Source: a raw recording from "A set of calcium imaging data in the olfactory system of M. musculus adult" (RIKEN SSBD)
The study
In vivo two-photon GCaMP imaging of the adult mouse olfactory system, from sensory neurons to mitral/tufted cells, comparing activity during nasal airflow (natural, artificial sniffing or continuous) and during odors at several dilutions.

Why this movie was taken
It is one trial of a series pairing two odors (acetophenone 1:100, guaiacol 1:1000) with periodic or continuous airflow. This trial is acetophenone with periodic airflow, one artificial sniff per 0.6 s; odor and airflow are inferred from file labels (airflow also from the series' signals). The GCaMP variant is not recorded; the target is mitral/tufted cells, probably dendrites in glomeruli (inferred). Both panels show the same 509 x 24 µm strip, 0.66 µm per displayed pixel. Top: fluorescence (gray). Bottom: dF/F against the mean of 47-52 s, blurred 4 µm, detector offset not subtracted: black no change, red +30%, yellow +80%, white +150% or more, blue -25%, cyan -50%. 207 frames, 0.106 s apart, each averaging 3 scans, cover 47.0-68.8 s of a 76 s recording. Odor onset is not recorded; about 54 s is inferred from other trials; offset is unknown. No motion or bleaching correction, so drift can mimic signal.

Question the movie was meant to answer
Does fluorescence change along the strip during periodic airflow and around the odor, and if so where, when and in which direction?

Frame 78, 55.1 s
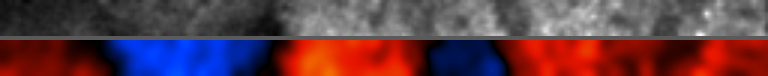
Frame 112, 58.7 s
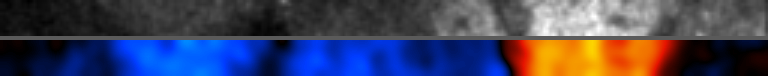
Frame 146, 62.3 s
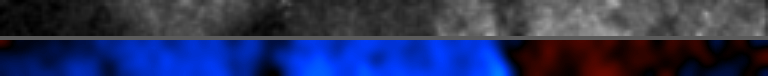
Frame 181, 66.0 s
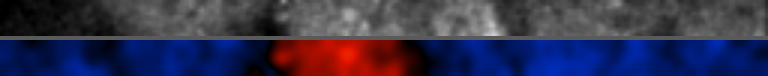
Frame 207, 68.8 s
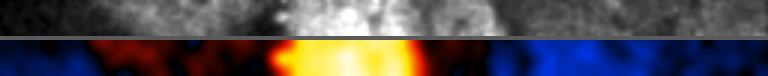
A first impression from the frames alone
The early odor burst and the late reactivation peak in different parts of the same patch. Seen: at 55.0-55.1 s dF/F inside the patch is highest on the side toward the dark gap. During reactivation the order reverses: a spot near the patch centre is already brighter at 65.0 s, is the part at or above its mean at 65.6 s while most of the patch is still slightly below, is the hottest point at 66.0 s, and stays strongest to 68.8 s. The notes treat the patch as one unit. Inference: different dendrites or cells, for example tufted versus mitral or different sister cells, may dominate the odor-onset and post-odor phases, with recovery starting in a subset before the whole tuft joins. If sensory input were uniform within the glomerulus, this would point to postsynaptic differences.

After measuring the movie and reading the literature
One glomerulus, different hot spots in different phases
Inside one odor-processing unit of a mouse's smell centre, a cell-sized spot that is not favored in the second wave of the response to an odor is the strongest point when activity rebounds later, in both recordings made under those conditions, although it does not start before its surroundings.

A glomerulus pools one receptor's sensory axons with mitral and tufted (M/T) dendrites. The first reader saw the middle patch hottest toward the dark gap at odor onset and hottest at its centre during later reactivation, and proposed that different cells dominate each phase, with recovery starting in a subset.

What went against that comes first. Cell identity and presynaptic origin cannot be tested here: one patch, one field, unidentified structures, no sensory-axon signal. The frames cited, 55.0-55.1 s, are a second shoulder; the true burst at 54.7-54.9 s has no consistent gap bias in the acetophenone periodic trials. In trial 84 the burst's spot-to-left ratio (1.30-1.41) almost meets the rebound peaks (mostly 1.40-1.50); only in 83 are they separate. The centre does not recover first: spot and left cross 10, 25 and 50% within a frame of each other.

What remains is a contrast between shoulder and rebound. The shoulder leans to the gap side in 3 of 3 acetophenone trials, more weakly in 83; the rebound leans to the centre in 2 of 2 periodic trials. Spot-to-left is 0.71-1.12 in shoulder frames and above 1.22 in 65 of 65 qualifying rebound frames; rebound sniff peaks of comparable size give 1.41 and 1.51. Tiling the patch without choosing a spot gives a phase change that repeats across trials at r = 0.82, with the left falling and the centre and right mostly rising. A cell-sized blob at the gap edge changes the same way.

Could processing make this? Each frame averages three scans and the color panel is blurred by 4 um, so a 10 um spot survives but sharper structure and kinetics are lost; the gray measurement avoids the color blur. The excerpt ends at 68.8 s, while the rebound is still growing. One optical plane cannot exclude a small focus change, although in-plane shift is at most 0.8 um and fine structure elsewhere holds at r = 0.93-0.99. Slow calcium may contribute, because the spot keeps a raised floor between sniffs, but a linear slow filter underpredicts the rebound.

Guaiacol with periodic airflow gives a reversible comparison: spot gain rises during odor and falls afterward in both trials, but hardly with continuous airflow.

I infer a shared tuft signal overlaid by a few cells or thick dendrites with their own weights. Sister-cell diversity is known (PMC6597857; PMC5890244). The shoulder-versus-rebound comparison inside one patch is what I did not find in print; the likely source paper was unavailable. Sparse labeling with axon imaging would decide it.

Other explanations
1. Slower calcium in a soma or thick dendrite, about 20% as a full account. For: the spot keeps a raised floor between rebound sniffs, so its ratio is highest at low amplitude. Against: a fast-plus-slow linear model fitted to frames 6-160 predicts a late spot mean of 0.285-0.306 vs 0.413 and 0.454 observed, and 0.09-0.12 vs 0.27 for the edge blob.
2. Sensory-input microdomains, about 10%; untestable here.
3. Brightness or nonlinear indicator, about 7%. For: the spot is about 1.27x brighter at rest and suppression is an equal fraction everywhere, -0.51. Against: comparable left dF gives about 0.9-1.1 in the shoulder and 1.41-1.51 at rebound peaks; the largest onset (trial 82, left dF 0.59) gives 1.07.
4. Drift or focus, about 6%. In-plane shift is at most 0.4 raw pixel, 0.8 um. Fine structure of other patches, baseline vs late, correlates 0.93-0.99, though drops to 0.93 leave room for a small or activity-linked change; z cannot be checked.
5. Bleed from suppressed neighboring patches, about 2% for the centre; it could contribute to the low right side in the shoulder, and so to the rise of right-hand tiles.

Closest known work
Nearest opened: PMC6597857 (passages read). Same: artificial inhalation, GCaMP, sister superficial tufted cells of one glomerulus differing in latency and time to peak, compared with the glomerular signal. Left as new: the contrast, within one patch, between an odor-onset shoulder and a post-odor rebound, which I did not see in the passages read.
PMC5890244 (passages read): sister M/T cells respond diversely to most ligands and alike to the strongest; spikes, first sniff after odor onset only.
PMC6397951 (passages read): onset latencies narrowly coordinated among juxtaglomerular cells of a glomerulus, in line with the shared timing here; mostly periglomerular cells.
PMC3578271 (passages read): ON, OFF and inhibited juxtaglomerular cells, a precedent for the edge blob; synthetic dyes, no map inside the tuft.
PMC6265328 (abstract only): axonal microdomains rare in OMP+/- and frequent in OMP-null mice; bears on rival 2.

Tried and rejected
Earlier start at the centre: no reproducible lead. First burst gap-biased: no, in the acetophenone periodic trials. Strong burst-versus-rebound contrast: small in 84, clearer in 83; the 21-tile log ratios are mostly within 0.35 but repeat at r = 0.88. Matched-amplitude ratio of 1.62-1.75 from phase averages: replaced by per-peak values of 1.41-1.51. In-plane motion: at most 0.8 um. Linear slow-calcium filter: underpredicts. Source paper and direct precedent: not found in the results seen.

